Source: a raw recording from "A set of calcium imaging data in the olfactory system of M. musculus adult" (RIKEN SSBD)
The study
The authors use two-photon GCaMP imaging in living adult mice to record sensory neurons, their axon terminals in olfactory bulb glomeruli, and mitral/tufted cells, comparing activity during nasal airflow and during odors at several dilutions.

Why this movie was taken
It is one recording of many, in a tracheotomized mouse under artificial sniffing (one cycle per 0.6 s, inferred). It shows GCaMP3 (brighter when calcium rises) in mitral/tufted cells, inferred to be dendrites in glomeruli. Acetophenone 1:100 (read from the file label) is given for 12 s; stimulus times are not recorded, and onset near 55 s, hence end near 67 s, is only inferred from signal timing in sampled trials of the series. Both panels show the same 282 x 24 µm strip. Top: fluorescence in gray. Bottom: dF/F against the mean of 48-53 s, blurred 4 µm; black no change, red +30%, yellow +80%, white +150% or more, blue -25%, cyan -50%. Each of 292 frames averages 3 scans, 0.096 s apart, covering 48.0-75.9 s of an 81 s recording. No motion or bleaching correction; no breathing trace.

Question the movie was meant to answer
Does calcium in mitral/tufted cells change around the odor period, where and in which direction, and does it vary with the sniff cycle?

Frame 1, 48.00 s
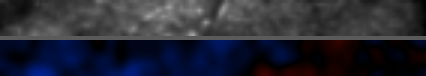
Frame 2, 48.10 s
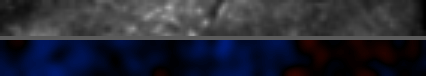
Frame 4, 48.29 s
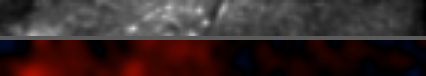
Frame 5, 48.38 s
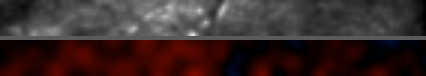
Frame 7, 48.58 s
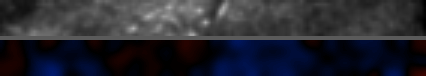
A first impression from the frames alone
Three neighbouring territories peak in sequence within a sniff: near side, band, then far tissue. Seen: the band follows the near side by about 0.05-0.1 s before, during and after the odor. The far tissue appears later still: it peaks at 56.34 s while the band is already falling, and in the late cycle the band peaks at 75.42 s and the far tissue at 75.61 s. At 70.24 s the near side is below its mean while the band is above, and the change follows the oblique cleft. Established: tufted and mitral cells can prefer different sniff phases. Inference: each glomerulus may have its own fixed sniff latency, set by receptor mechanosensitivity, sensory input or local inhibition; the order may also reflect a different mitral-to-tufted mix. Only the near-band lag is well supported here, because the far phase rests on few cycles.

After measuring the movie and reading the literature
Odor retimes one patch within the sniff cycle
In one field of a mouse's smell center, one patch brightens with its early neighbor in each artificial sniff, but at the start of the odor it runs about 90 milliseconds behind that neighbor and in step with a later one, then returns, in all four recordings.

What cannot be tested comes first: no airflow manipulation, flow trace, second odor or reference channel is available, so the cause of these timings is inference, and all four recordings show one field and one odor.

Each artificial sniff makes the mitral/tufted signal in this strip brighten and dim. The first reader saw three territories do so in a fixed order: near side, band, far tissue. The first step is real. The band trails the near side in four of four movies, by 70-110 ms before odor and 53-78 ms after it, and the delay arises as a step at the oblique cleft, in eight of eight pre- and post-odor tests. Such a step suggests a border between glomeruli.

The second step is not general. Far tissue follows the band in four of four movies only early in odor; in every other period it does so in two of four. A planted 50 ms lag is recovered well before and during odor, so those negatives mean something; after odor the test is weak.

The near side hides a more interesting change. Its left part, L, and central part, C, are nearly in step before odor (2-18 ms apart). Early in odor C runs 88-100 ms behind L and within 8 ms of the band; late in odor it has partly returned, and afterwards it is back with L. Twelve of twelve early-odor windows show it, at 66-118 ms, while none of 28 windows outside odor exceeds 49 ms. It repeats in three of three movies when the region is drawn from the first alone, and survives removal of saturated pixels. So a fixed latency per territory fits the band and fails for C.

The picture is not perfectly clean. The border between L and C is graded during odor, C's lower rows shift only partly, and one movie overshoots after odor.

Leaked light would need the band's share of C to jump from at most 0.18 to at least 0.67. Slower indicator decay should spare the trough, yet the trough shifts by a similar amount. In-plane motion is far too small; focus movement is not excluded. Scan timing and averaging cannot switch on with odor.

The best reading is that each territory has its own sniff rhythm outside odor, probably driven by airflow, and that acetophenone re-times one of them. This is essentially known: PMC12506969 describes Iwata and colleagues, 2017, probably the source but not openable, as finding glomerulus-specific oscillations whose phase shifts with odor. What remains is one well-repeated example of a patch falling into step with its neighbor.

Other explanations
1. Scan timing, projection, averaging or excerpting (under 2%). Single-plane strip, no projection known. Averaging 3 scans coarsens time to 0.096 s equally everywhere, and the lags come from fits over many cycles. The row offset is at most about 36 ms and constant. The excerpt covers all three periods. Spatial smoothing can blur borders but cannot switch a lag on.
2. Clipping (under 2%). 1.2-2.2% of C's pixels saturate early in odor; excluding them leaves the result.
3. Motion (about 2%). Measured sniff-rate shift times the intensity gradient gives at most 0.0008 of baseline in C and 0.0037 in L, against rhythms of 0.05-0.18. This covers in-plane motion only; focus movement is not excluded without a reference channel.
4. Scattered light from band into C (about 4%). For: in odor C's phase is fully described as about 0 L + 0.67-0.94 band. Against: before odor the band share is only 0-0.18, and an optical share should be fixed. The lag also dips to 64 and 52 ms beside the cleft.
5. Slower indicator decay at high calcium (about 3% as whole cause). It should delay peaks far more than troughs; trough and half-rise shift too, and L and band brighten at least as much (0.92, 1.07; C 0.90).
6. One fixed latency per glomerulus (first reader). Fits band against L (58-115 ms throughout); refuted for C in 4 of 4.
7. Different mitral-to-tufted mix (about 20% as contributor to fixed offsets). Untested; a fixed mix alone does not predict a reversible shift.
8. Smooth wave along the strip. Rejected pre and post, 8 of 8; in odor a line fits better in 2 of 4.

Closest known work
Nearest opened: PMC12506969 (opened in passages). It restates Iwata et al. 2017: glomerulus-specific oscillation and odor phase shift. Same principle; the passages read do not describe two neighbors coming into step.
Iwata et al. 2017 (not in the collection, not opened).
PMC13116878 (opened, passages): airflow-driven glomerulus-specific activity; no phase measurement in the passages read.
PMC7378796 (opened, passages): sniff-locking and phase preference of sensory terminals and mitral/tufted cells; no odor re-timing of adjacent glomeruli in the passages read.
PMC6597857 (opened, passages): diverse inhalation latencies of mitral/tufted cells under artificial inhalation; single inhalations, few clean-air responses.
PMC6397951 (opened, passages): glomerulus-specific onset latencies over about 150 ms in juxtaglomerular cells; different cells, odor onset only.
PMC8059884 (opened, passages): variable-latency glutamate input; cites glomerulus- and odorant-specific sensory latencies.
PMC6596515: could not be opened.
What is left as new: only the particular regrouping of C with its neighbor in this field.

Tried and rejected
Constant near-band-far order: far follows band in 4 of 4 only early in odor. A band/far step: a step fits slightly better than a line there in every test, but its column wanders over 103-131 pre and post (111-119 in odor). Smooth gradient pre and post. Onset order: L, C and band cross threshold within one 0.096 s frame of each other, far 1-6 frames later, too coarse to rank the first three. Absolute drift of L by 26-28 ms was not interpreted. The motion script failed in a check and was rerun in a check. The C region was first drawn after seeing all four maps; a check repeats it with a region from main only.

